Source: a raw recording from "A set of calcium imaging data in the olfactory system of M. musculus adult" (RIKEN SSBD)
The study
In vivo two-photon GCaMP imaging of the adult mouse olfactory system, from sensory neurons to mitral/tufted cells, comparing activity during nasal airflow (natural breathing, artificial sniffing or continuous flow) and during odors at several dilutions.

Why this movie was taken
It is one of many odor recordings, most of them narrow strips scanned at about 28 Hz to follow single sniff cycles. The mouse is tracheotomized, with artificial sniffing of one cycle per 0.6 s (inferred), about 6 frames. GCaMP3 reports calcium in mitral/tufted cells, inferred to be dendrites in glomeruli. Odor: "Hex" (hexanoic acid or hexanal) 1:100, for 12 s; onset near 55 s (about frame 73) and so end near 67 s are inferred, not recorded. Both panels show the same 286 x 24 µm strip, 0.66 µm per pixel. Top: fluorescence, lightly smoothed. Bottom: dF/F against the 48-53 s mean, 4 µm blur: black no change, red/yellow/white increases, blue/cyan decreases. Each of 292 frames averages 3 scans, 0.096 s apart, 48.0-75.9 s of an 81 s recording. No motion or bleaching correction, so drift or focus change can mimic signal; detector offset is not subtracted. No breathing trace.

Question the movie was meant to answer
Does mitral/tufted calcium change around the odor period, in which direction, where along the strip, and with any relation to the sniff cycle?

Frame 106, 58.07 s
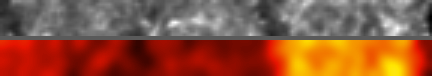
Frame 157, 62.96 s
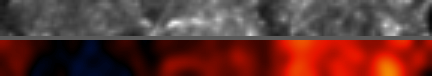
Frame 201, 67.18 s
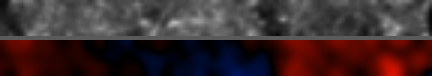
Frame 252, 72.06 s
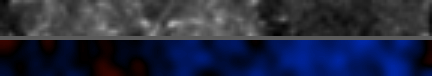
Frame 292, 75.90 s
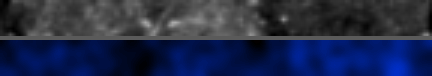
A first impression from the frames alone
The most strongly driven glomerulus loses resting calcium and its airflow pulses together after odor, while the first territory keeps pulsing. Seen: the dim territory slides from about 11% above baseline at 67.18 s to about 12% below by 68.2 s. It stays there to 75.90 s, with pulses cut from about 4% to about 1%. The first territory still swings (positive at 72.64 and 75.04 s, low at 71.87 and 75.90 s) at about three quarters of its earlier size. Joint loss of tonic and phasic signal suggests that airflow-driven glutamate release itself is reduced in that receptor channel. That would mean odor adaptation cross-adapts the mechanical or airflow response of the same sensory axons. Established: a long odor can adapt sensory neurons for longer than this recording. Inference: airflow and odor share an adaptable step, or presynaptic inhibition lasts many seconds. Focus drift and bleaching are not excluded.

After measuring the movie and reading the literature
After odor, one glomerulus pulses less with sniffs
In 4 of 4 repeats from one field of a mouse olfactory bulb, the glomerulus most strongly driven by a 12 s odor fell below its earlier calcium level for about 8 s after the odor and lost about two thirds of its pulse to each sniff, while two neighbors fell less and lost less.

What could not be tested comes first: no no-odor trial, sensory-axon, glutamate or reference-dye recording was available, so the cause below is inferred. All counts are repeats of one field and one odor.

Before odor, three glomerular territories brighten with each cycle near 1.66 Hz, the assumed artificial sniff. In trial 13 the third territory, the strongest odor responder, falls from +10.6% at 67.2 s to -12.1% at 68.2 s and averages -12.5% to the end. Its swing per sniff shrinks from 9.1% to 2.6%. In 4 of 4 trials it settles at -10 to -13.5% and keeps 29-39% of its swing; the first territory keeps 63-86% and the second 59-85%, and both differences exclude zero in 4 of 4. The neighbors dip too, so this is a bias toward the driven channel.

Could display or averaging make it? Three-scan averaging leaves about six frames per sniff and is the same before and after. Gray and color panels agree, and clipping is negligible. The excerpt ends before recovery, so duration is a lower bound. Lateral shift occurs in three trials but hardly in trial 12, which has the same effect; sharpness does not fall. The fall follows odor offset, crossing zero at 67.6-68.0 s in 4 of 4. An axial shift or larger detector offset is not excluded.

Three results weaken the reading. Swings in the third territory had already declined to 0.75-0.82 between pre-odor halves in 3 of 4 trials. Swing and level already covaried before odor, and a crude extrapolation predicts much of the later loss, so tonic and pulse loss may be one effect, possibly exaggerated by GCaMP3. And the pixel-level link to odor response fails in trial 11.

Less sensory input is my leading explanation: suppressed mitral/tufted calcium usually accompanies reduced glutamate (PMC8059884), and prolonged odor lowers peripheral drive (PMC4585128). Inhibition, afterhyperpolarization or terminal inhibition predict the same signal. Cross-adaptation of a mechanical response is untested: the pulses might be trace odor.

The nearest opened paper, PMC4585128, shows depressed odor responses minutes after odor. What remains is a lower resting level with smaller clean-air pulses in the first 8 s, in one glomerulus. The probable source, Iwata et al. 2017, could not be read and may plot it. The deciding test is axon or glutamate imaging of this glomerulus in clean air before and after odor, with no-odor trials.

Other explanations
1. Bulbar or postsynaptic: recurrent or lateral inhibition, M/T afterhyperpolarization, loss of external tufted drive (about 25%). For: predicts the same joint fall; the milder dips in G1 and G2 fit diffuse inhibition. Against: must last about 8 s; glutamate pairing in PMC8059884 argues against it as the usual cause. Not tested.
2. Presynaptic inhibition of terminals (about 12%). For: glomerulus-specific. Against: 8 s is long. Not tested.
3. Indicator cooperativity: lower tonic calcium makes GCaMP3 pulses look smaller (about 12% as sole cause of the pulse loss). For: the pre-odor covariation of swing and level. Against: does not explain the level fall.
4. Trace odor or airflow change when the valve closes (about 5%). For: flow not recorded; G1 also falls. Against: weaker flow would not by itself select the best odor responder.
5. Focus, motion or bleaching (about 4%). For: small pre-odor decline in 3 of 4 trials and lateral shifts in 3 of 4. Against: the fall follows odor offset in 4 of 4; trial 12 has almost no shift; sharpness does not fall; with the display black level (about 66% of raw G3) removed, G3 keeps 62-69% of brightness but 29-39% of swing. An axial shift, or a true offset above that black level, is not excluded.

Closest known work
Nearest: PMC4585128 (opened by passages). A 30 s odor reduces later glomerular odor responses to 70% at 1 min, recovering by 6 min, with cross-habituation to a similar odor, attributed to less peripheral input. Same: post-odor depression of M/T glomerular signals. What is left as new: the resting level and clean-air sniff pulses of the driven glomerulus fall together in the first 8 s.
PMC8059884 (opened by passages): M/T suppression below baseline tracks reduced glutamate, OSN adaptation listed as one cause. Differs: window ends 500 ms after a 3-4 s odor; no clean-air pulse test in the passages read.
PMC13116878 (opened by passages): resting glomerular activity depends on airflow and OSN spiking. Differs: slow ratios over minutes.
PMC5951802, PMC8369031 (review), PMC7378796 (sniff-locking), PMC4672005: opened by passages; habituation, adaptation or sniff-locking, and no post-odor pulse loss in the passages read.
Grosmaitre 2007 and Connelly 2015 (mechanosensitive OSNs) are cited in PMC7378796; not opened.

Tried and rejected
Lateral motion, repeated frames, saturation or black clipping as the cause. 
Residual G3 pulses as noise: rejected, 8-14 times the floor in 4 of 4. 
Effect confined to G3: rejected. 
Pulse loss as independent of the level fall: not established. 
Most odor-responsive pixels lose most: not reliable; partial correlation -0.52, -0.44, -0.41 in trials 12-14 but +0.07 in trial 11. 
Bright puncta as references: unusable, ratios 0.56-1.08. 
Recovery within the recording: slight at most, last 1.8 s still -9 to -13%. 
No-odor control: unavailable.

